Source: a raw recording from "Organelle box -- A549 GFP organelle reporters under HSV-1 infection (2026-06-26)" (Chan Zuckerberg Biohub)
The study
Live A549 human lung adenocarcinoma cells, each well carrying one GFP-tagged organelle marker, were left uninfected or given mCherry-tagged herpes simplex virus 1 (HSV-1) at MOI 3 and imaged by spinning-disk confocal.

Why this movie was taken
It is one of 32 infected fields (wells B2, C2) filmed with this marker, alongside 9 uninfected control fields (well A2), in a collection covering several organelle reporters. Nobody chose it for what it shows, and it may be uneventful. Four panels show one field: top left, GFP-tagged H2BC21 (chromatin marker), maximum projection that may not span the cells' whole depth; top right, label-free phase, one plane; bottom left, the virus's mCherry, which fills infected cells, one plane; bottom right, Hoechst (DNA), one plane. Scale 0.352 µm per pixel. Seven frames, at 0, 3, 6, 9, 12, 15 and 18 h after virus was added; cells can move, divide or detach unseen between frames. Fluorescence is reduced in size, with gamma 0.7 and fixed contrast; the brightest parts can saturate. Bleaching, drift and focus are uncorrected. Fields of one well may overlap and are not independent replicates.

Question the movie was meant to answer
No specific question is stated; in general, do the chromatin marker, DNA stain, cell shape and viral mCherry signal change over 18 h after virus is added, and if so, when and in which cells?

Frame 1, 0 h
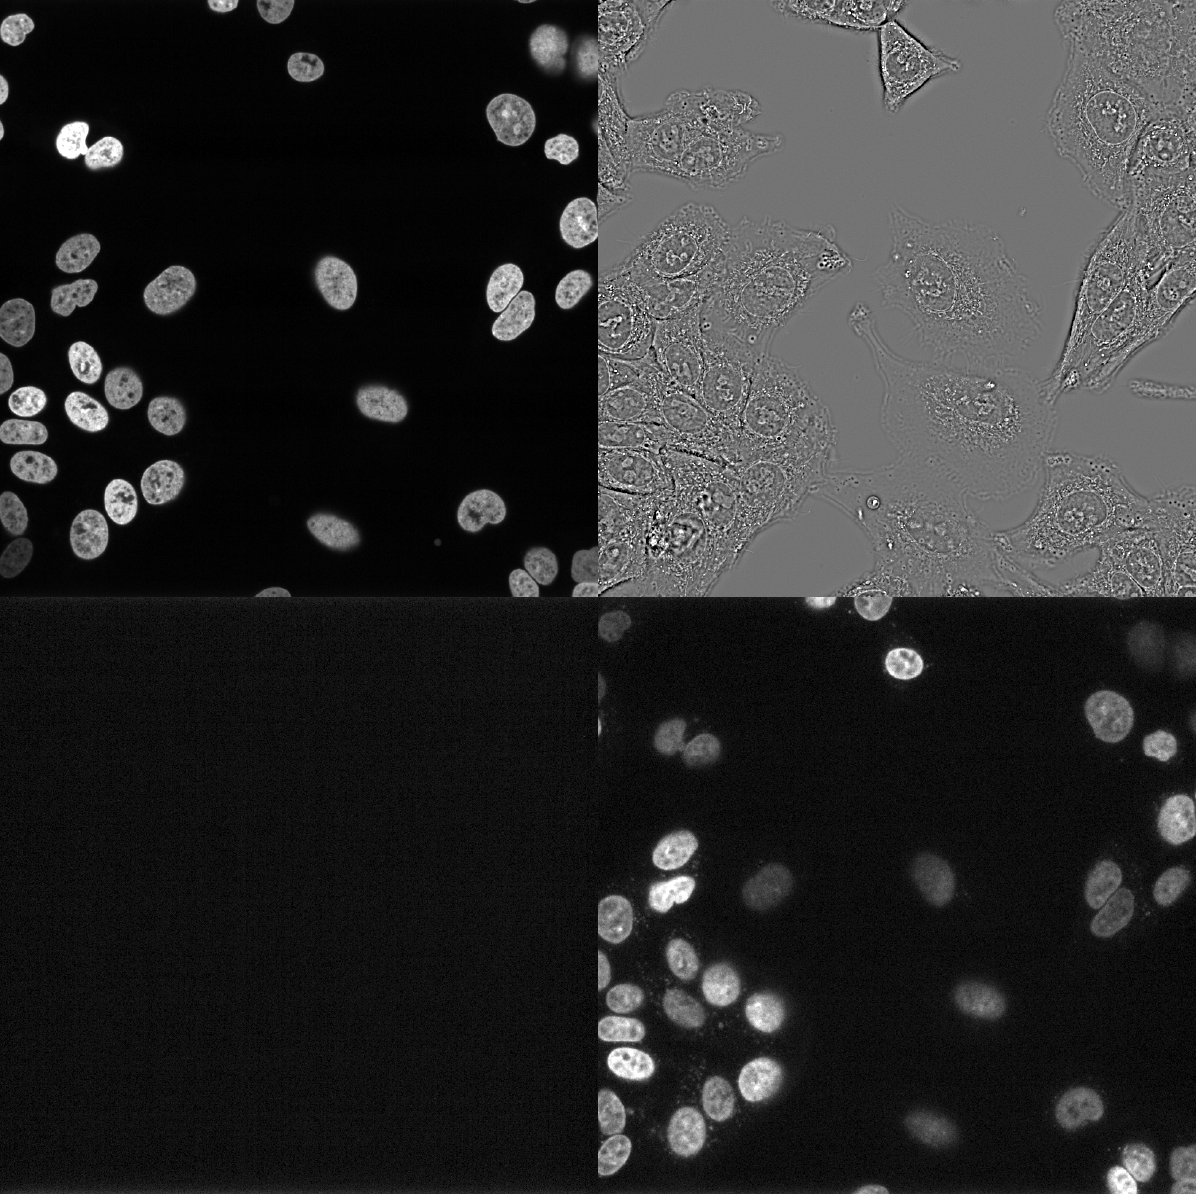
These A549 lung epithelial cells are interphase and not yet expressing viral mCherry, so this frame is the baseline. They lie flat in cohesive islands, with a few broadly spread cells in the open space between, and in phase their nuclei show clear outlines and dense nucleoli. H2BC21-GFP is built into nucleosomes and so maps host chromatin: it fills each nucleus with a fine mottle, leaving dark gaps where nucleoli, poor in chromatin, sit. I see no condensed mitotic chromosomes.

Chromatin marker and Hoechst do not rank nuclei alike. The touching pair at the upper left is among the strongest for GFP yet modest for Hoechst, so marker expression probably differs between cells, while dye uptake, efflux and focal plane may add to the spread. Each nucleus is therefore best compared with itself.

HSV-1 delivers its DNA through nuclear pores and replicates in the nucleus. In other work, its replication compartments enlarge there, push host chromatin toward the nuclear rim and disrupt nucleoli, and cells round up. The experiment asks whether and when that happens here. The blank mCherry panel cannot show which cells have taken up virus, because the reporter must first be made. At MOI 3, random (Poisson) delivery would leave about 5% of cells without an infectious particle.

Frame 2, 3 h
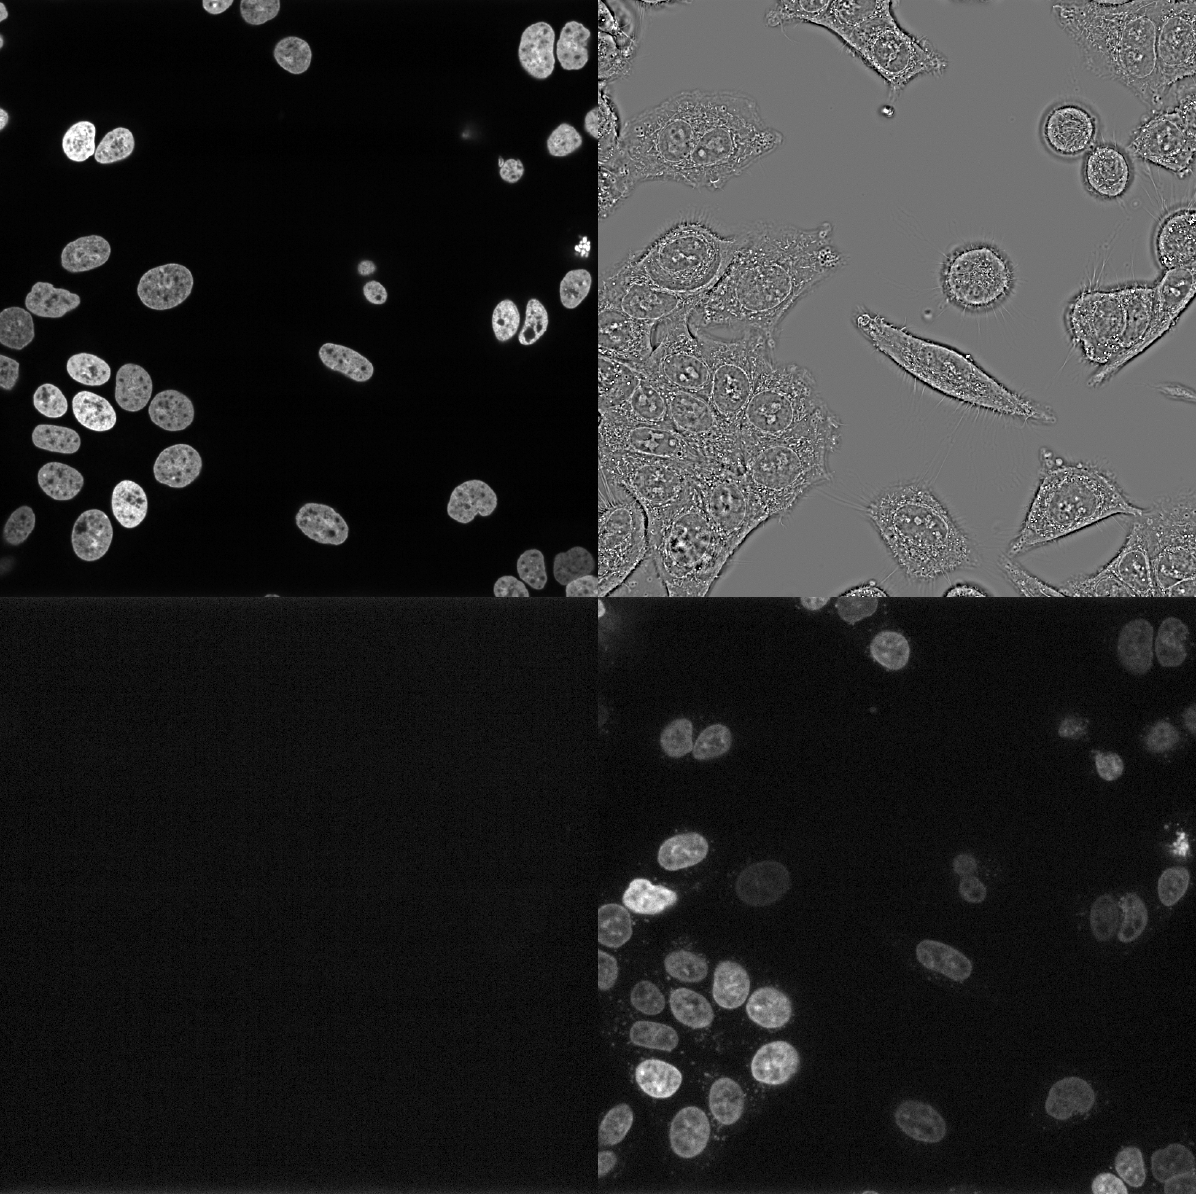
Within 3 h, the broadly spread cells in the open space pull in while the large island stays flat. One becomes spindle-shaped and another compact and angular, both fringed by fine fibres, probably retraction fibres left at old adhesion sites. The cells together cover about 9% less area, whereas in three uninfected fields the covered area grows by 3-15% over the same time. Early virus-driven cytoskeletal change is therefore likelier than handling alone. Viral expression is only just detectable: the contracted right-hand cluster carries a very faint, cell-shaped mCherry signal, and other cells are not clearly positive.

Some rounding is mitotic. A round cell at the right edge has condensed, clumped chromosomes, strong for both H2BC21 and Hoechst. Above it, two touching round cells with small nuclei replace a large interphase cell, so it probably divided. The central spread cell is now round, with two small, unequal nuclei in one visible outline: recent division, failed cytokinesis or nuclear fragmentation could explain this.

Most nuclei show crisper dark gaps, partly from better focus. In the faintly positive cluster, one nucleus is bent and has large chromatin-poor holes, possibly early replication compartments, enlarged nucleoli or folds.

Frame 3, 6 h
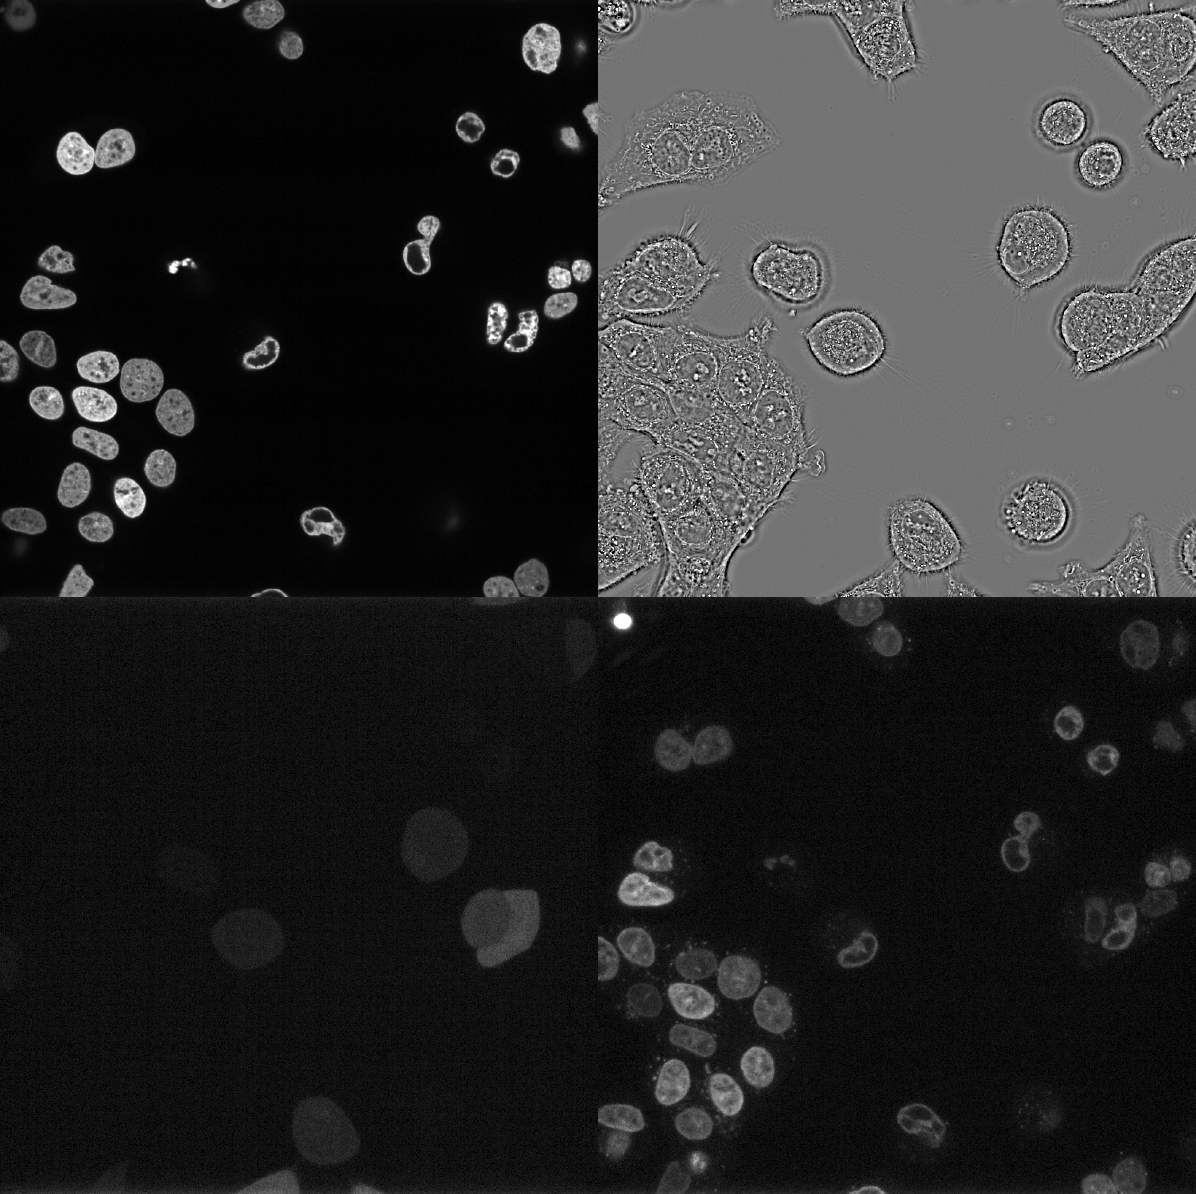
Infection is now clearly reported, and host chromatin is reorganising, mostly in isolated, contracted cells. mCherry fills the central round cell, the former spindle cell (now rounded), both cells of the right-hand cluster and the lower central cell. Their nuclei carry large gaps, with H2BC21 and Hoechst at rims and strands, so host DNA itself is displaced. Expanding viral replication compartments probably cause this, though no viral marker confirms it. The bent nucleus's holes have enlarged, favouring early compartments at 3 h.

The two touching round cells have similarly hollow nuclei but only barely detectable mCherry, several times fainter than in the central cell. A similar degree of chromatin displacement therefore goes with very different reporter levels. The central cell's two nuclei now share a chromatin neck, making a deformed, lobed nucleus likelier than completed division.

The large island stays mostly flat, mottled and mCherry-negative, perhaps from later or less infection. However, a nearby rounded cell, faintly mCherry-positive, contains compact chromatin clumps: mitosis or dying chromatin. At the right edge, two small nuclei probably descend from the earlier mitotic cell.

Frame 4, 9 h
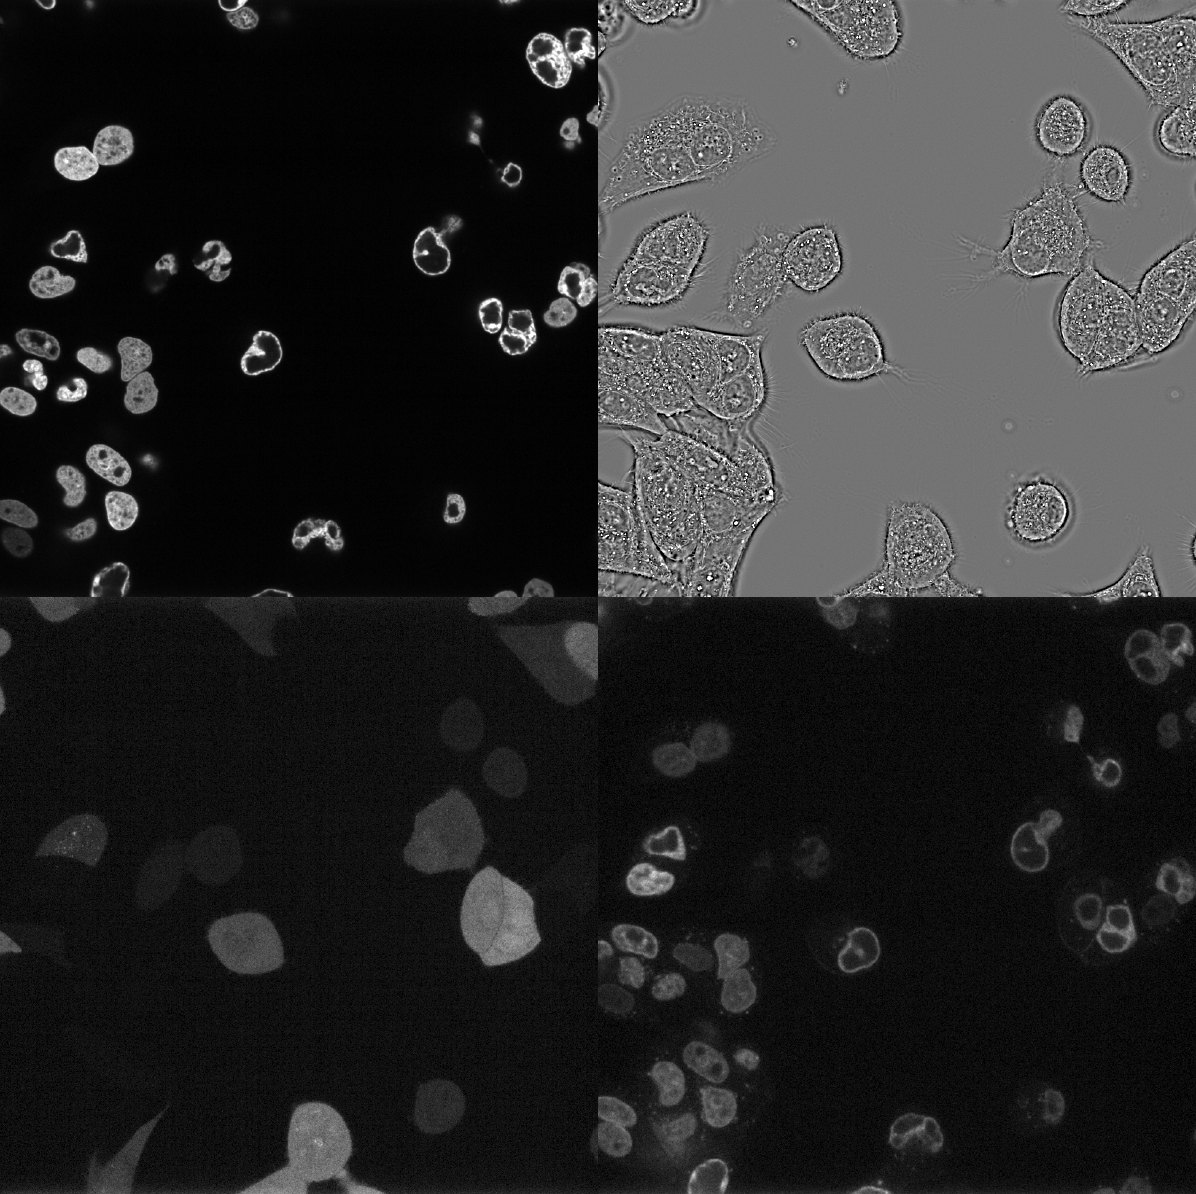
Viral gene expression is rising while replication compartments probably expand. mCherry brightens in every cell already clearly positive. The central cell's and former spindle cell's hollow nuclei enlarge in cross-section, from about 180 to 240 and 120 to 185 µm², leaving H2BC21 and Hoechst mostly as thin rims with a few strands or foci. The two touching round cells brighten from barely detectable to plainly positive, so reporter accumulates in nuclei that were already hollow. A chromatin thread between their nuclei suggests a bridge left by incomplete segregation.

Infection also appears in more cells: the upper-right nucleus hollows out and, in the left-hand pair, one nucleus is hollow in an mCherry-positive cell, which already carries small bright puncta, while its neighbour's stays filled. The compact clumps seen at 6 h have given way to two nuclei in adjoining, faintly positive cells, favouring mitosis over death.

The large island contracts and some nuclei become lobed, but most of its cells lack clear mCherry; the upper-left pair stays flat and mottled. The central cell extends processes again, so rounding is reversible here.

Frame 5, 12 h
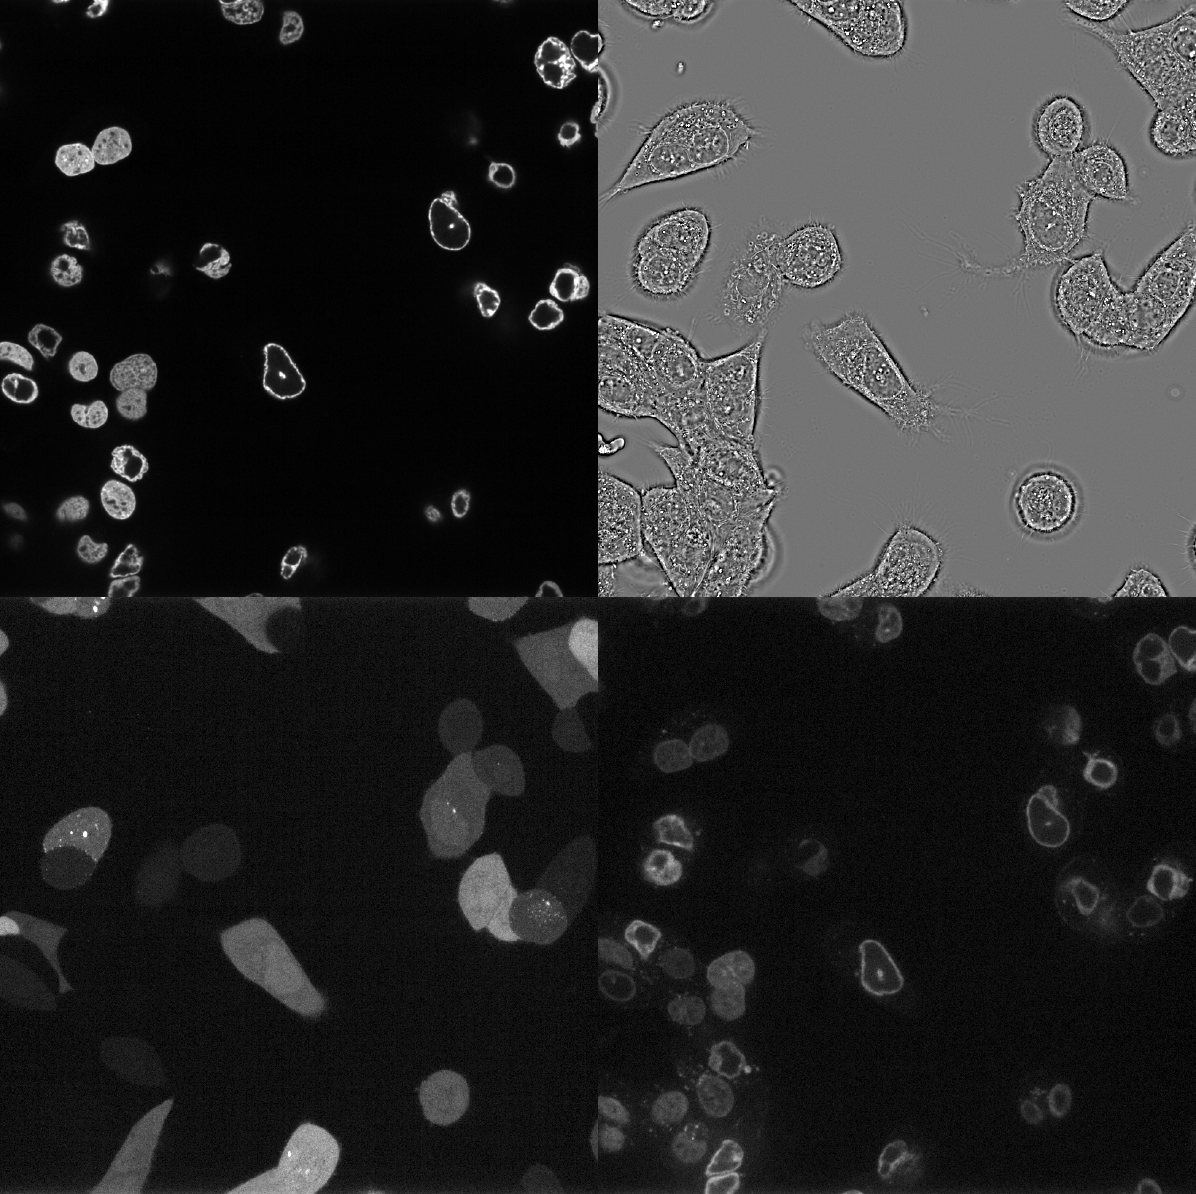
Nuclear remodelling is reaching an advanced stage in the first infected cells and spreading into the island. The former spindle cell's nucleus enlarges to about 240 µm² while the central cell's holds at about that size; both are now close to their outlines before contraction. In each, H2BC21 thins to a rim around one small inner focus. Hoechst matches this, so host DNA is confined there, probably by coalescing replication compartments; the focus may be chromatin beside a nucleolar remnant.

Hollowing now appears in several island nuclei and in the previously filled nucleus of the left-hand pair, where that cell's mCherry is still much weaker than its neighbour's. Conversely, one lower-island cell has a trace of mCherry around still mottled nuclei, so reporter and remodelling do not follow one fixed order. These later cells may have received less virus, started more slowly or been infected by spread; the timing cannot distinguish these.

Bright mCherry puncta multiply in several positive cells, perhaps aggregated or vesicle-trapped reporter. The former spindle cell elongates again, leaving trailing fibres, so it still remodels its adhesions. The upper-left pair contracts but keeps mottled chromatin and no detectable mCherry, so contraction alone does not identify infection.

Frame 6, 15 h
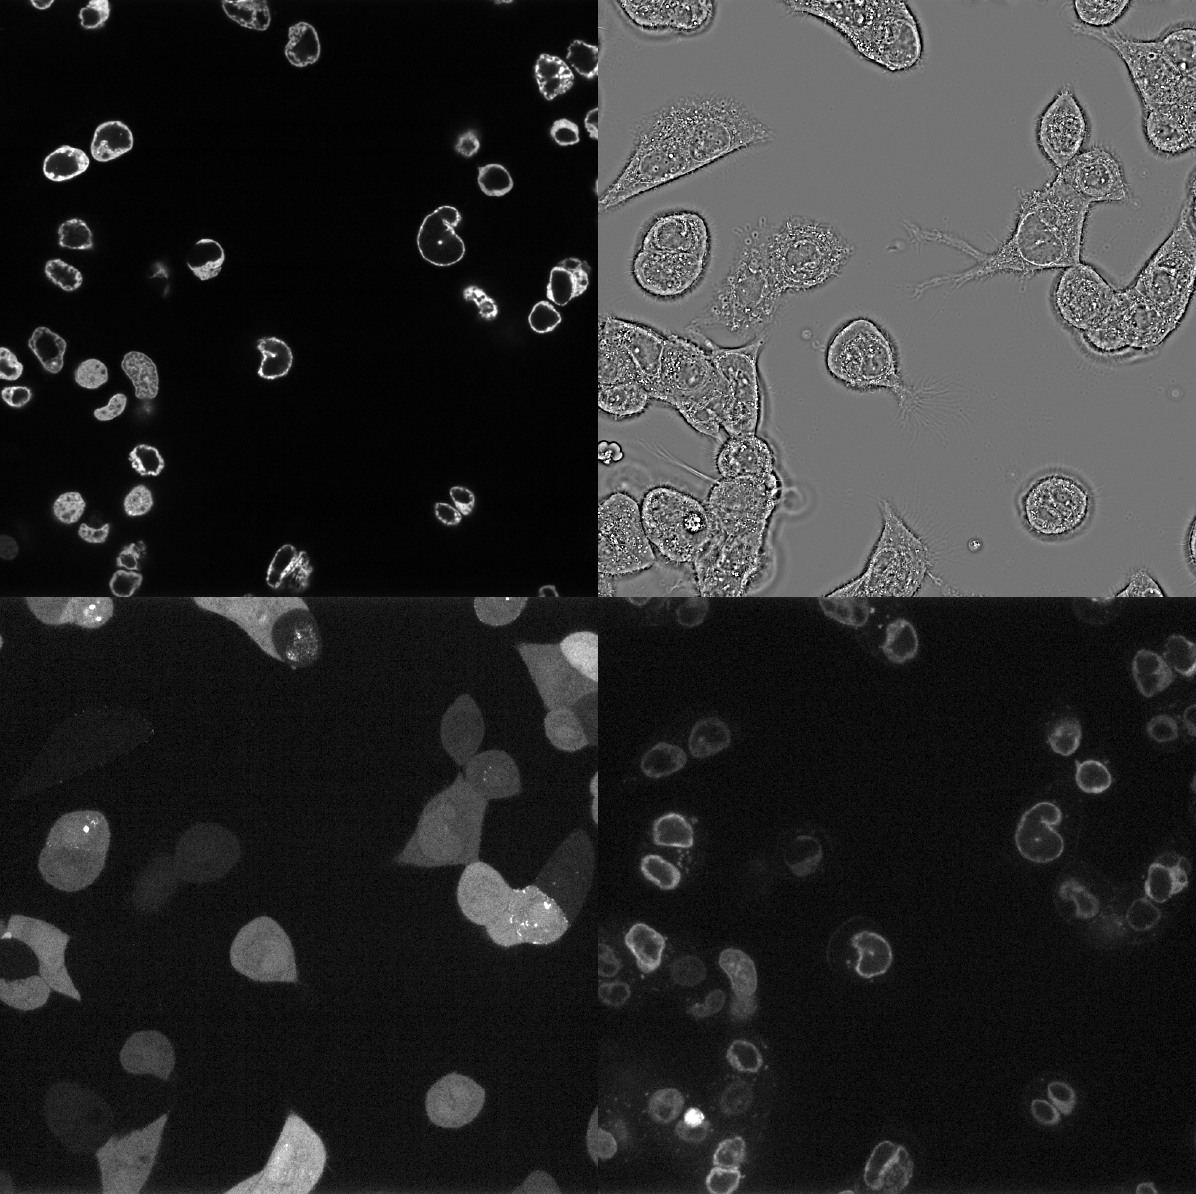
Chromatin displacement now reaches the upper-left pair. Within 3 h their mottled H2BC21 has moved to rims with coarse clumps, and Hoechst shows matching hollowing. The cells spread again, and mCherry becomes faintly detectable in the same interval. Which came first is therefore unresolved, but nuclear remodelling is already extensive when reporter is only starting to accumulate.

Viral expression rises mainly in later cells. The dimmer cell of the left-hand pair catches up, several island cells brighten, and puncta multiply in the right-hand cluster. Other island nuclei stay filled, so infection remains asynchronous. One lower-island cell is plainly mCherry-positive while its nuclei remain mottled, the opposite balance to the upper-left pair.

The first infected cells change shape more than brightness. The former spindle cell rounds onto trailing fibres, while its nucleus and the central cell's become deeply indented, perhaps from cytoskeletal force on chromatin-depleted nuclei.

In that lower-island cell, a Hoechst-bright, granular body without matching H2BC21 sits against a crescent-shaped nucleus and leaves a dark hole in the mCherry. It may be engulfed dead-cell debris, though a corpse lying on top is possible.

